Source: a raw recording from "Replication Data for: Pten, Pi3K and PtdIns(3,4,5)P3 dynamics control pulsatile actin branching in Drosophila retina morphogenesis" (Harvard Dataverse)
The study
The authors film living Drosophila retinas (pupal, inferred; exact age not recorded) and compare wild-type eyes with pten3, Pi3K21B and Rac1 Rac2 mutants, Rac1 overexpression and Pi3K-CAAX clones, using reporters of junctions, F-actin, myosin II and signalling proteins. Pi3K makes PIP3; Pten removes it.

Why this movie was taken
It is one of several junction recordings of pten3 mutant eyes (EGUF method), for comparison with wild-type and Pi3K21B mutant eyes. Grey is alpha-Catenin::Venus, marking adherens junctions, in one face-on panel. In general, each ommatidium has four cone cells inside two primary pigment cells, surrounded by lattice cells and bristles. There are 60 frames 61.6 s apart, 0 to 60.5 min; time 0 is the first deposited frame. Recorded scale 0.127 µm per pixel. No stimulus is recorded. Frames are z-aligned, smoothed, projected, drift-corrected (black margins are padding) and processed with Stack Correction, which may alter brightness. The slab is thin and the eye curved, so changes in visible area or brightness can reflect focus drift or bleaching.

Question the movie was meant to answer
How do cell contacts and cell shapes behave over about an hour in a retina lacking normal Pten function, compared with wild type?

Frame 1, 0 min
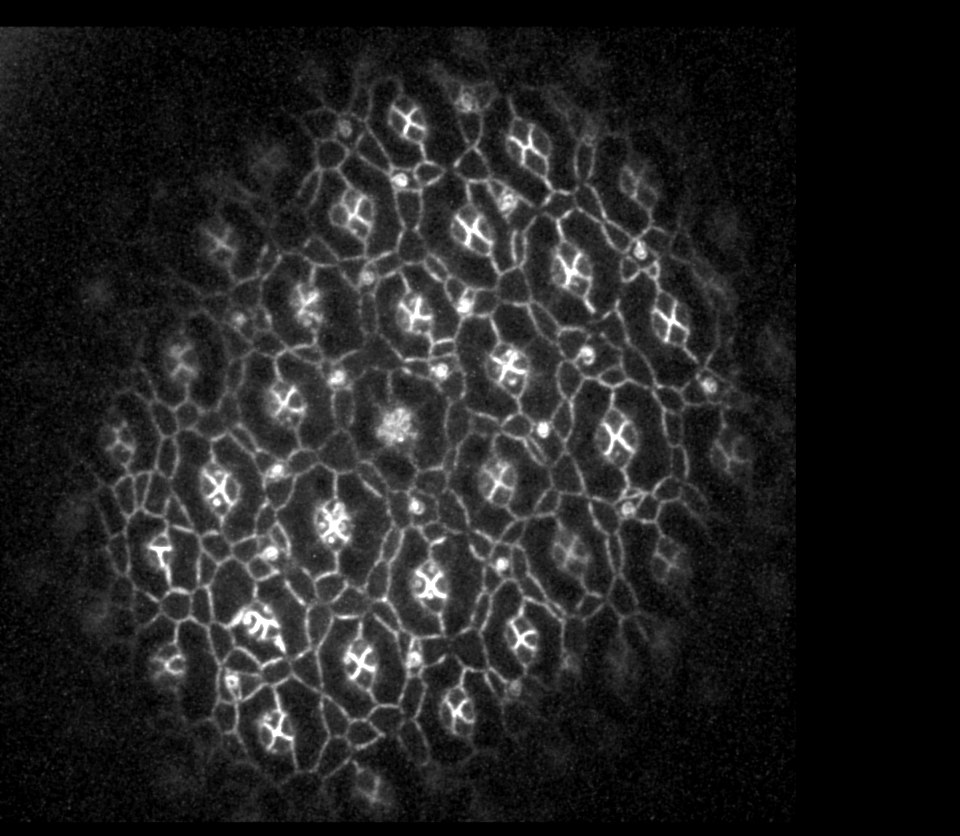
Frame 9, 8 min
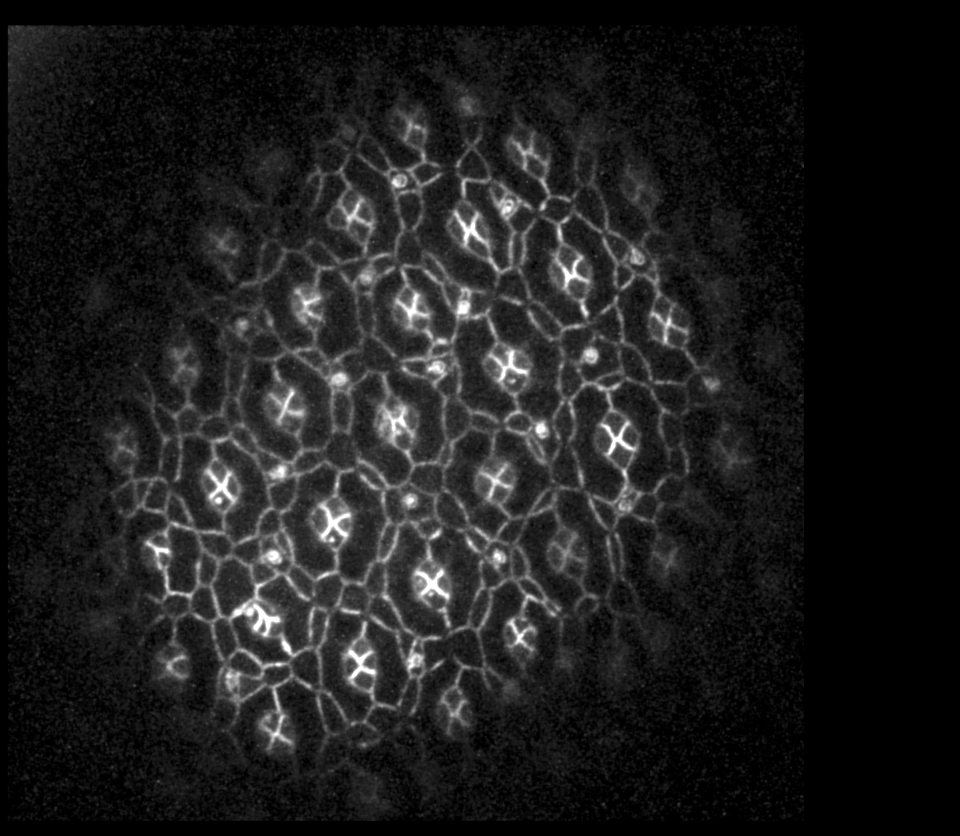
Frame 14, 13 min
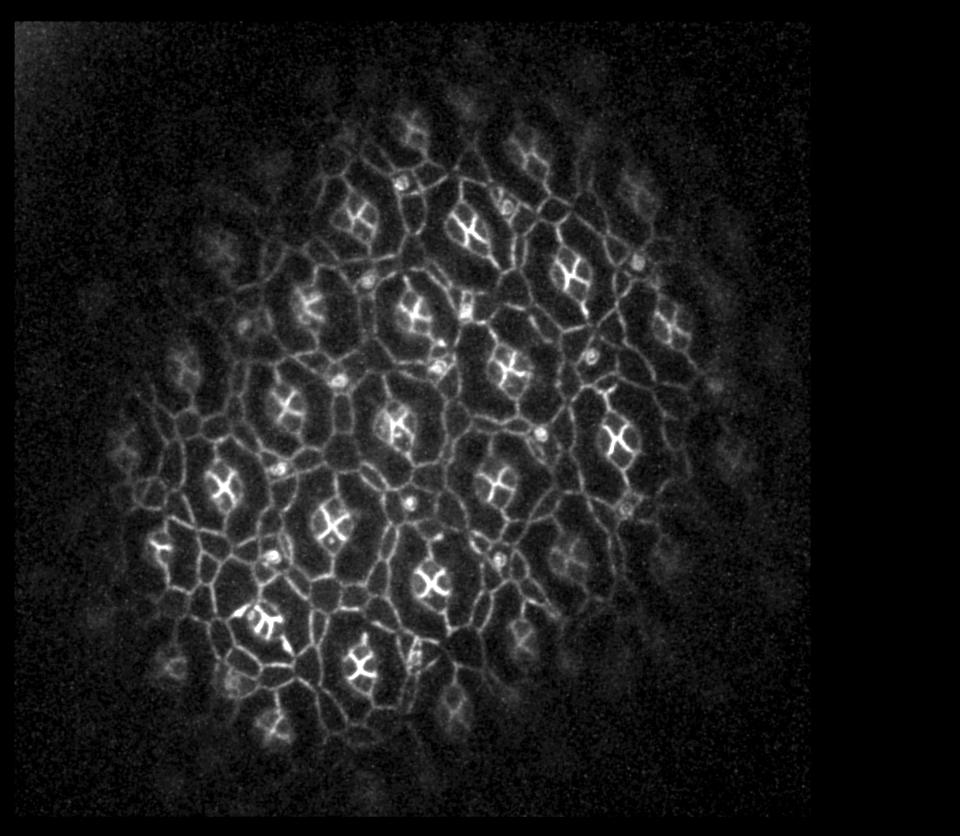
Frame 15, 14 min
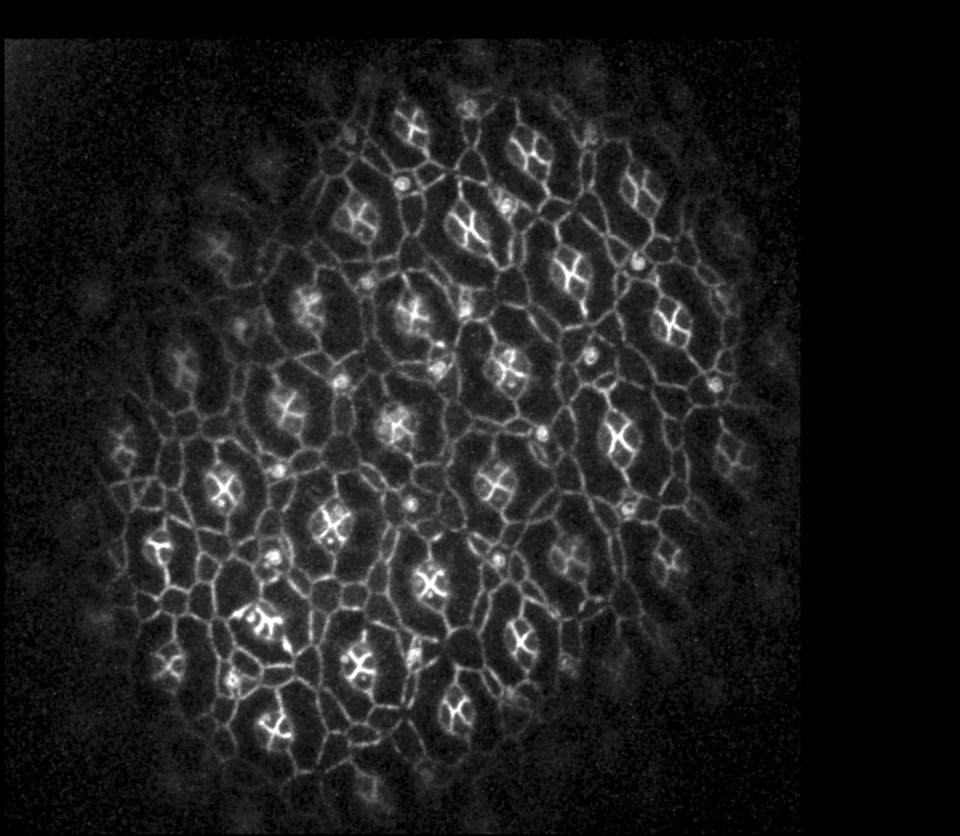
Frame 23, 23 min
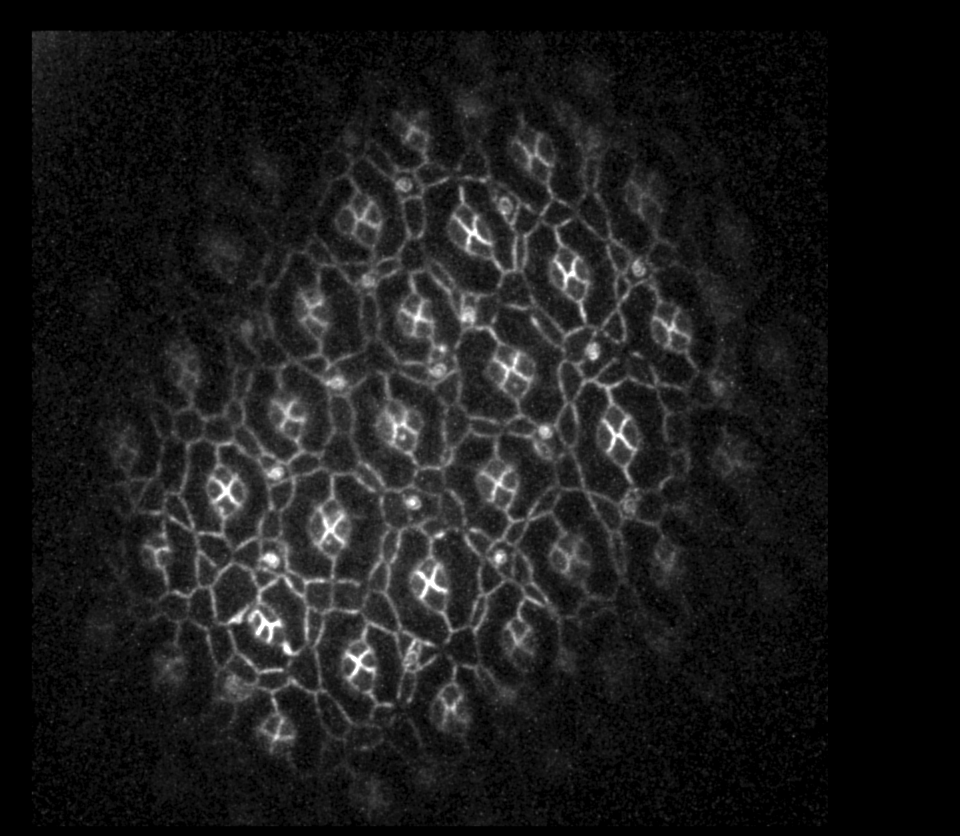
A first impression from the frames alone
Spatially clustered cone-cell pattern defects, stable for an hour. Frames show one cone group with contorted junctions and a neighbour with three arms from the start. A third, three-armed group is seen when focus reaches it at about 39 min, while most other legible groups have a four-armed cross. The patterns return after refocusing, so they are not passing deformations. The normal count is four cone cells (established). Inference: a local recruitment or survival fault, which may arise from disturbed Pi3K/PIP3 signalling, from chance, or from the EGUF background. The clustering is the unusual part: a local cause would cluster defects, whereas independent random loss would scatter them.

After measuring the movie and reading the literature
Misbuilt cone-cell groups near one another
In one fly eye lacking Pten, 3 of 35 readable lens-cell groups, all close together, have an abnormal junction pattern; similar faults occur in other mutant eyes, including one with the opposite signalling defect, so this is probably an ordinary building fault whose cause these movies cannot show.

The tests that would decide the question, cone nuclei counted blind in EGUF-only, pten3 and rescued eyes, cannot be run on these movies. What follows concerns junction patterns only.

Each unit of the fly eye normally carries four cone cells whose junctions make a small cross. In this pten3 eye 3 of 35 legible units depart from it, near the lower-left edge. One (A) is contorted and many-pronged in all 60 frames. One (B) is a three-cell Y in its sharp frames from 1 to 45. One (C) is a Y in frames 39-45 only. So one of three is followed for the hour. A and C are not neighbours; a normal unit, D, lies close to both. A does not look like simple cell loss; extra or fused cells are possible, but that is inference.

The deposited frames are aligned, smoothed projections of a thin slab. D shows that blur alone can hide an arm. That could account for C, less likely for B, which stays a Y whenever sharp. An automated arm count agreed for B (three arms in 38 of 45 frames, never four) but failed on A and C and miscounted several normal units, one of them in half its frames.

Clustering is suggestive at best. Two neighbouring pairs against 0.34 expected gives p about 0.03, but the patch was picked because it looked clustered, and with C removed p is 0.10-0.12. In pten3 movie 5 the faults cluster only if doubtful cases count; in pten3 movie 1 the two are not neighbours.

Faults occur in 3 of 3 pten3 eyes, 8 of about 130 units. They are not confined to pten3: a Pi3K21B eye, where PIP3 should fall, has one three-armed unit and perhaps a contorted neighbour. Rates do not differ: against Pi3K21B (1-2 of 70) p is 0.17-0.50, and against wild type (0 of 38) 0.20. One pooled comparison reaches 0.043 and loses it (0.12) if the doubtful unit counts. Both mutants are EGUF eyes, so mosaic history or background is a live cause, but untested: there was no EGUF-only control.

Missing, extra and misarranged cone cells are standard scored errors (PMC2737617). The source paper could not be found; its record is silent. What remains new is a few instances in live pten3 eyes. I judge these real but ordinary developmental faults, cause unknown.

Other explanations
1. Excess PIP3 in pten3 disrupts cone recruitment or survival, about 20%. For: 3 of 3 pten3 eyes; 8 of about 130 against 0 of 38 wild type; against wild type plus Pi3K21B pooled with only the clear case (1 of 108) p 0.043. Against: that p is 0.12 if the doubtful Pi3K21B case counts (2 of 108); pten3 against Pi3K21B p 0.17-0.50; against wild type p 0.20. Groups within an eye are not independent. 
2. Focus, projection or drift, about 5% for A and B and 15-20% for C. For: normal D lost arms when blurred; C is sharp for about 6 min at the edge. Against: B is a Y in all its sharp frames. 
3. Chance nearness of independent faults, about 40%, compatible with the main account. For: significance rests on three faults, falls for pair counts if A or C is removed, and the patch was picked after viewing. Against: distance p 0.003-0.007 when C is included. 
4. Mounting injury, under 5%: A and B are already abnormal at frame 1. Not excluded.

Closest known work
PMC2737617 (opened at search words) is nearest: it scores missing, extra and wrongly arranged cone cells as standard pupal-eye errors and notes position-specific defects in some mutants. Same: the kind of fault, and uneven position. Different: dissected eyes, and the passages read give no Pten case and no neighbour test. What is left as new: only these instances in live pten3 eyes and a suggestive cluster in one. PMC3411472 (opened at search words): EGUF as eyeless-Gal4 UAS-FLP for whole mutant eyes; no cone-cell passage returned. PMC5443664 (opened at search words): cone-cell shape and N-cadherin; no passage on wrong numbers returned. PMC3914906 (abstract only): Bar genes inhibit excess cone cells; different genes.

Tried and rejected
Focus as the whole explanation for A and B. Three mutual neighbours (rejected). One-hour stability for B and C (not shown). Pten-specific fault (not supported: three-armed Pi3K21B case; rates not different). Robust clustering (not shown: lost for A and B without C; strict set in movie 5 and movie 1 not significant). Arm count as a stand-alone classifier (fails on A and C and on several normal groups). Literature searches for Pten and cone number and EGUF control defects found no direct match.

